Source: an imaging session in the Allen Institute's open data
# A motor cortex neuron that peaked after the water it was meant to earn

For 22 minutes, one neuron in a mouse's motor cortex controlled a water spout. When the cell brightened, the spout moved toward the mouth. Mice usually get better at this task within minutes. This one got worse, and the neuron produced most of its signal after the water had arrived, when it could no longer earn anything.

The cells around it followed different parts of the task. A group of five became active just before the neuron did. One of the five responded to single steps of the spout, which drew no clear response from the controlling neuron itself. Drinking quieted most of the cells, and the outcome of each attempt was still visible in the circuit when the next began.

## The circuit and the task

The cells lie 125 µm below the surface of primary motor cortex, in the upper part of layer 2/3. They are excitatory neurons carrying the calcium indicator GCaMP6s, which brightens quickly after spikes and fades slowly. Two-photon imaging followed 23 hand-picked cells about 19 times per second in a head-fixed, seven-month-old female mouse. Activity is given as percent change from a cell's resting fluorescence, which includes some glow from surrounding tissue, so sizes are approximate.

Each trial began with the spout withdrawing, followed 0.18 s later by a sound cue. Whenever the chosen cell, the "conditioned neuron", exceeded a brightness threshold, the spout advanced in steps of about 0.7 mm. Nine steps within ten seconds brought it into reach, and a lick then released water. The next trial waited until the cell had been quiet for half a second. The settings were eased twice, near trials 4 and 30.

The mouse succeeded on 56 of 93 trials. The cell really was in control: its trace, passed through a model of the spout fitted to this session, reproduces nearly every outcome. The same cells were also imaged for about five minutes of rest beforehand.

One feature was unusual. Every trial ended with a scheduled period of blue light, typically 2.5 s, during which imaging was blind. Similar pulses came during one of the two rest periods. The mouse had received a virus that the records do not name, so the light's purpose is unknown.

For comparison, Daie and colleagues (2026, bioRxiv preprint) found that mice in this task raise the conditioned neuron's activity over tens of trials, while most surrounding cells change little. The measurements below come from one session in one mouse, and the mechanisms offered are interpretations.

## The conditioned neuron rose twice

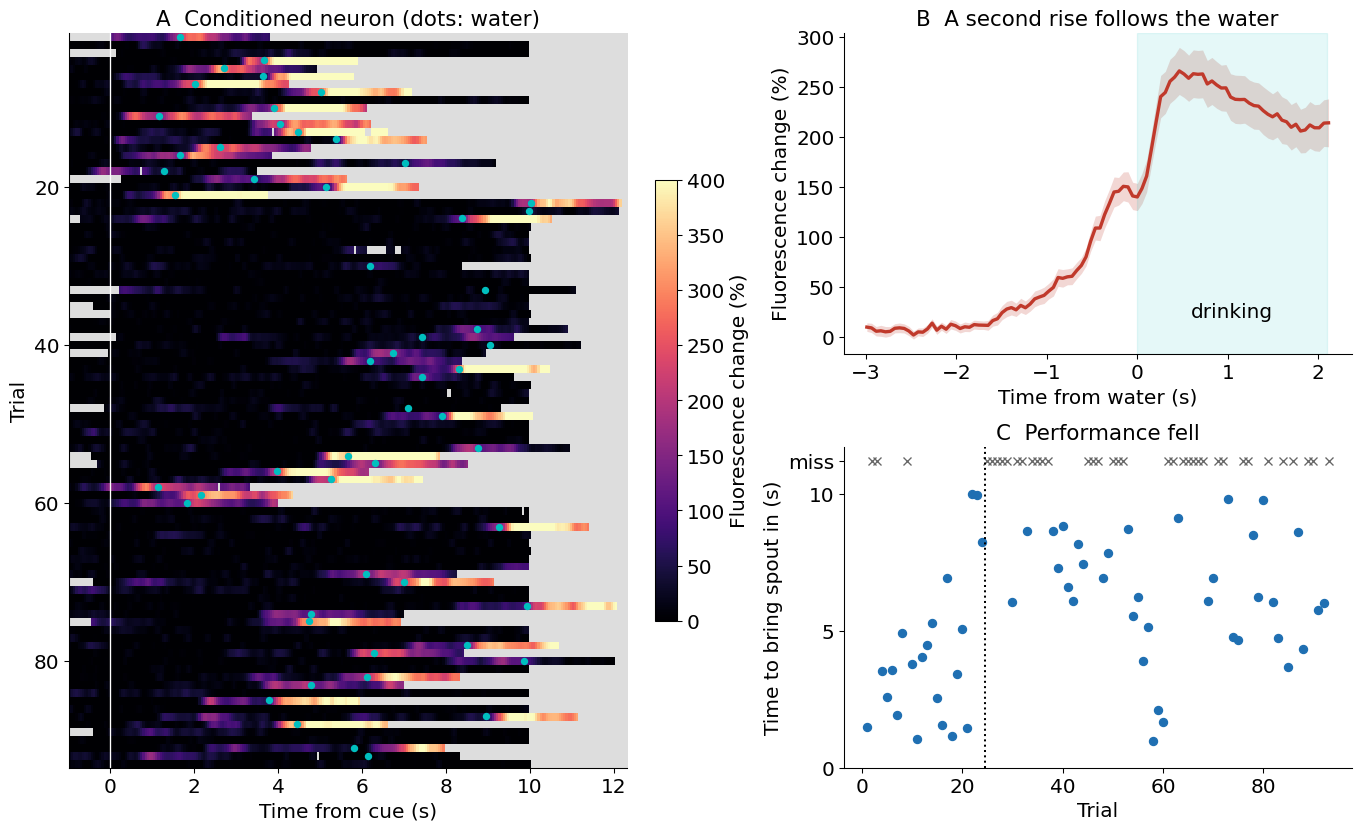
*The conditioned neuron on every trial (A; grey marks unusable imaging or time after the trial), its average around water delivery (B), and the mouse's performance (C). Bands in all figures show standard errors.*

The neuron won water with bursts, meaning sustained rises of more than 50%. It burst before the spout arrived on 54 of 56 successful trials, and on only about a fifth of the 37 misses. On average, about five of the nine steps came in the last second.

By the time the water came, the cell had levelled off at about 145%. Then, 0.10 to 0.15 s after the rewarded lick, it rose again, to about 260%. The slow indicator carries some of the first burst forward, but it cannot turn a plateau into a fresh rise. The two seconds or so of drinking took up 12% of the imaged time and held 61% of the cell's burst signal. The periods when the cell could move the spout took up 64% of the time and held 16%, partly because a good burst soon brought such a period to an end.

The drinking response was no simple copy of tongue movement. The mouse licked 14 to 16 times in the two seconds after every reward. Yet the neuron averaged more than 300% on 24 rewards and less than 50% on 11. Its best match was another cell excited by drinking, whose response grew and shrank with it from reward to reward (rank correlation 0.56).

The cell may receive two inputs, one during the attempt and one during consumption. The second may reflect posture or an internal state that varies while licking stays the same. A large drinking response did not make success on the next trial more likely.

## The neuron started strongly, then fell back to its resting rate

The mouse won 21 of the first 24 trials (88%) and 35 of the remaining 69 (51%). On successful trials, the median time to bring the spout in grew from 3.6 to 6.2 s. The drop was abrupt, with only 2 successes in trials 25 to 37, and the recovery afterwards was partial (59%). These dividing lines were drawn after seeing the data. Equal thirds of the session decline more gently, with 22, 18 and 16 successes out of 31.

While it had control of the spout, the neuron began about 15 bursts per minute of quiet in the early trials and 6 later. At rest it had also begun about 6. Its resting activity, played through the spout model at the brightness the cell had in the later trials, would have won a little over half of them, much as the mouse did. The task therefore drove the cell well above its resting rate for about five minutes. After that, it did about as well as it would have by carrying on as it had before the task.

The mouse still wanted the water. It collected every reward and licked a median 0.10 s after the spout arrived, both early and late. That is so fast that it was probably already licking as the spout approached.

Part of the decline may have been optical. The cell's resting brightness fell 17% by the end, taking it further below the threshold, although the typical neighbour did not dim. Early on, measurement noise alone could have won about a third of trials, and later only 2%. Restoring the early brightness and threshold in the model lifts later success from 51% to roughly 55 to 70%, still short of 88%. Together with the lower burst rate, which allows for dimming, this points to a real loss of drive to the cell.

## Five cells acted together, just ahead of the neuron

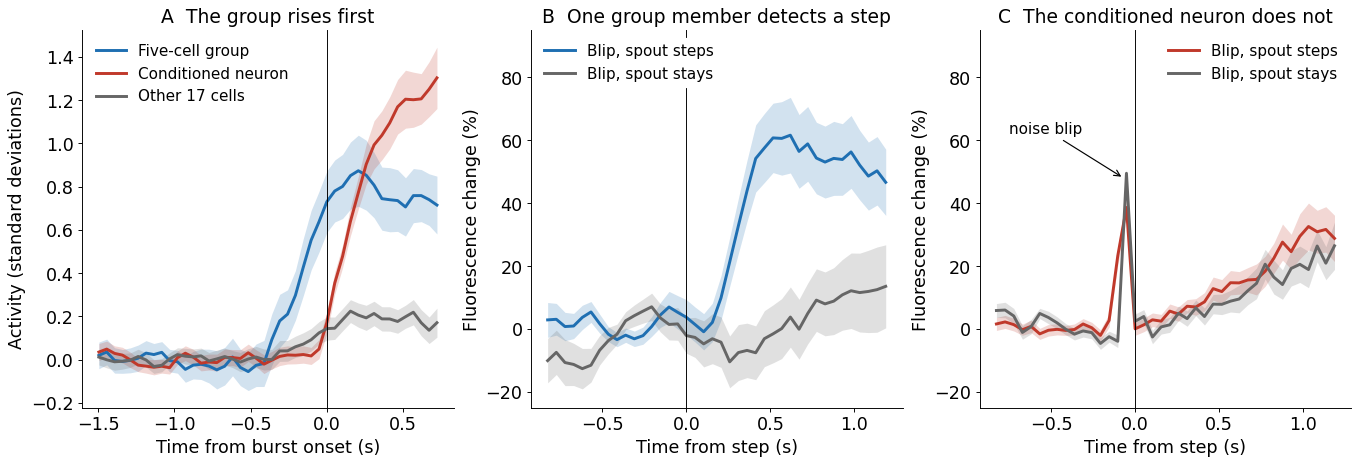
*Activity around the start of the conditioned neuron's bursts (A). Responses to noise blips that did or did not move the spout, in one group member (B) and in the conditioned neuron (C).*

Most cells were nearly independent of one another. Five, picked out as the largest exception, had an average pairwise correlation of 0.33, against 0.04 among the 17 other neighbours. Their correlation was 0.31 in each half of the session, although only three of them clustered together tightly in both. It remained 0.26 once average responses to cues, steps and water were removed, and about 0.2 once fluctuations common to the whole field were removed.

The group existed before that day's task began. Its members were correlated at 0.23 and 0.28 in the two rest periods, so the task recruited an existing pattern.

Across 48 bursts that began from quiet in mid-trial, the group reached half its rise 0.28 s before the conditioned neuron (95% interval 0.20 to 0.36 s). A measure that does not depend on picking burst onsets gives a shorter lead, 0.10 to 0.15 s. The other cells rose only a quarter as much.

The link was loose. Of 128 surges in the group, 27% were accompanied or followed within about a second by a burst in the conditioned neuron, against 10% of arbitrary moments. Most surges came to nothing.

The group could excite the neuron directly. Equally, both could follow a common command, perhaps for a movement such as licking, with the conditioned neuron needing stronger input to fire. In either case, the cell that mattered was an unreliable follower of a pattern that the circuit produced readily.

## Feedback from the spout reached a different cell

The threshold sat so close to resting brightness that momentary blips of measurement noise often moved the spout. Of 681 steps, 36% came with no sign of real activity in the conditioned neuron. This made a natural experiment, because the spout sometimes moved without the cell having asked for it. Other blips left it still and serve as a control.

One member of the group responded strongly. After 146 noise-driven steps it rose by an average of 52%, starting about 0.2 s after the step, although only about two steps in five drew a clear rise. After 132 blips without a step it changed by −3%. It responded even to the first two steps of a trial (about 40%), with the spout far out of reach. Two other cells gave borderline responses of 10% or less.

The conditioned neuron showed no clear response. It rose 6% after a step and 5% after a control blip, and it went on to burst in 11 to 15% of cases after either. This argues against an attractive explanation for its bursts, in which each step excites the cell and so triggers the next.

News of a single submillimetre step therefore reaches upper layer 2/3 within a fraction of a second, but it affected few of these cells. In the published task, a pole on the spout signals its position to the whiskers (Daie and colleagues). In the whisker region of motor cortex, single pyramidal neurons receive both cortical and thalamic sensory input (Goz and Hooks, 2023, eNeuro). Touch is thus a plausible route, though the sound of the motor or a quick movement in reaction would fit too.

## Drinking quieted most of the circuit

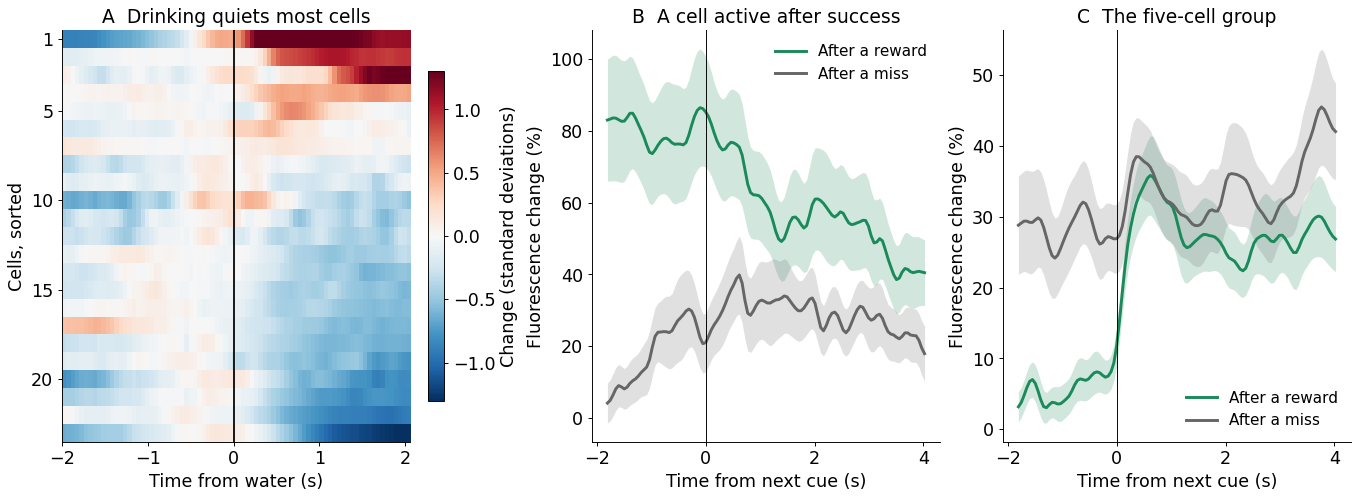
*All 23 cells around water delivery, with the conditioned neuron in the top row (A). Activity around the next cue, split by the previous outcome, for trials 25 to 93 (B, C).*

The conditioned neuron's drinking response put it in a minority. One to two seconds after the water, 16 of the 23 cells were less active than just before it. Four were more active, and a fifth gave only a brief early response. All five group members fell. The step-detecting cell lost half its signal in about 0.9 s.

This was more than the end of a pre-reward peak, since 13 cells also fell below their average for the whole attempt. No cell changed reliably at matching times on missed trials. The brain did shift by about a micrometre during drinking, but that explains the drop poorly. On trials when they were already quiet, 15 of the 16 suppressed cells barely dimmed, whereas cells sliding out of focus should dim regardless.

Water seems to switch the circuit from one set of cells to a smaller one. The drive behind the attempt may simply stop, or the drinking cells may recruit local inhibition. Inhibitory neurons were not imaged. The conditioned neuron was unusual in rising with the group beforehand and then parting from it when the water came.

## The last outcome was still present at the next cue

The next cue came a median of seven seconds after the water, usually several seconds after the last lick. The circuit had not reset by then. One cell stood at 87% just before the cue if the previous trial had been rewarded, and at 23% if it had not. The five-cell group showed the reverse, 8% after a reward and 29% after a miss. These values come from trials 25 to 93, where both outcomes were common.

The first cell's activity was not leftover indicator signal from the reward, because that cell fell silent during drinking and switched on afterwards. The group, meanwhile, was still active after a miss, as though the attempt had never ended. Once the next trial started, it stood at about the same level after either outcome.

Over the whole session, activity in the 22 neighbouring cells before the cue identified the previous outcome with 73% accuracy on held-out trials. Chance is 50%, and time-shifted controls never exceeded 63%. The same activity predicted the coming outcome with 45% accuracy, no better than guessing. Successes did come in runs, however: the mouse won 71% of trials after a reward and 42% after a miss.

Daie and colleagues describe similar activity lasting from reward to the next trial, liken it to movement preparation, and find that connectivity changes concentrate in such cells. Here it clearly reflected the past, and whether it helped the next attempt is unresolved. It need not be a memory, since after a success the mouse has just drunk and the spout is still beside its mouth.

## The response to trial start faded while the response to steps survived

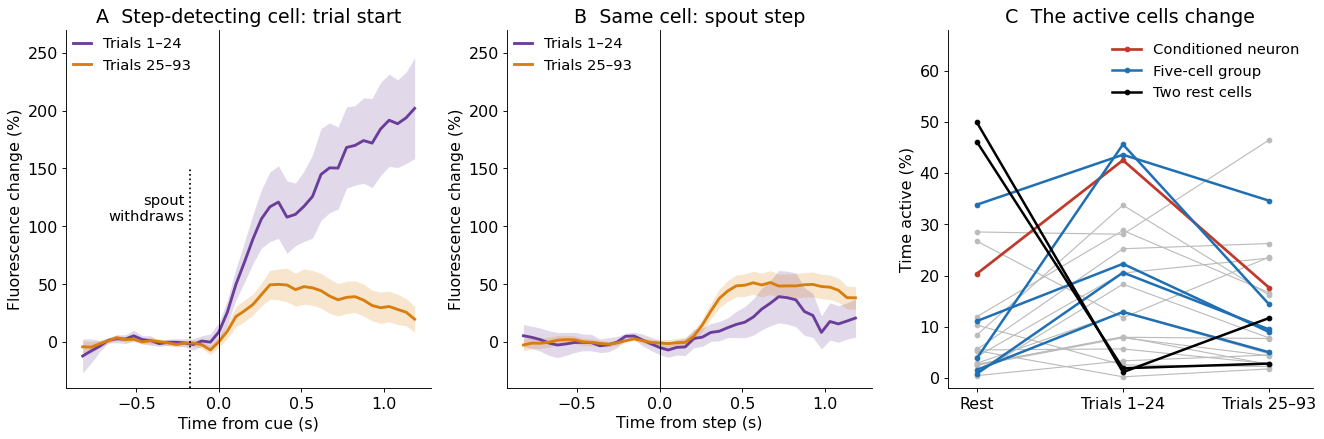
*The step-detecting cell's response to the start of trials that followed a reward (A) and to isolated noise-driven steps (B), early and late. The share of time that each cell was clearly active (C).*

Starting the task changed which cells were active. The two busiest cells at rest, active 51% and 46% of the time, dropped to 1 to 2% during the first 24 trials. The five-cell group went the other way, from 10% to 28%.

Across the session, the start of a trial excited 14 of the 23 cells and suppressed none. The trigger may have been the spout leaving the mouth rather than the sound. No cell responded reliably after a miss, when the sound was the same. And the step-detecting cell began to rise about 0.2 s after the withdrawal, the same delay as after a step.

Much of this recruitment then wore off. The group's active time fell back to 14%, and one of the two rest cells recovered to 12%. On trials following a reward, the group's response in the second after the cue shrank from 70% to 25%. The loss held after allowing for the greater number of spout steps early on. It was smaller in the first 0.3 s, so what faded most was the sustained part.

The step-detecting cell shows that this was not simply a worsening image. Its response to trial start fell from 163% to 42%. Yet a single step still raised it by about 50% in the later trials, no less than in the early ones, when isolated steps were few. The cell was still visible and still responsive to the spout.

A reasonable guess is that the mouse first met each new trial with a vigorous action or a surge of arousal, which drove the group and sometimes carried the conditioned neuron along. As that waned, so did the bursts. Two results limit this account. Within the later trials, the group's activity after the cue did not reliably predict how fast the spout came in. And the population's change fits a gradual drift as well as a sudden switch near trial 24.

## Why learning failed remains open

Three explanations remain, and all are guesses. The feedback may have been too unreliable to teach anything, since 76% of steps on missed trials came without real activity in the cell. Effort may have declined even though the mouse kept drinking. Or the blue light, nearly four minutes of it in total, may have acted on the circuit.

The evidence on the light is thin. When it was given at rest, fluorescence across the cells was 6 to 9% of baseline lower just after a pulse than before, an uncertain effect from about a dozen pulses that could come from either the neurons or the detector. Rebound from the light does not explain the response to trial start, because the group changed by only about 5% at a similar delay after pulses at rest. No task trials ran without light, so any effect on learning is untestable.

Body movement and pupil size were unavailable, and any of these signals could partly reflect them. Cell positions were also unavailable, so it is unknown whether the five partners sit close together. What the session does show is that cells in one patch of cortex followed different events. One registered the spout's steps, another reflected the last success, and 56 rewards did not make the controlling cell any more active when it counted.

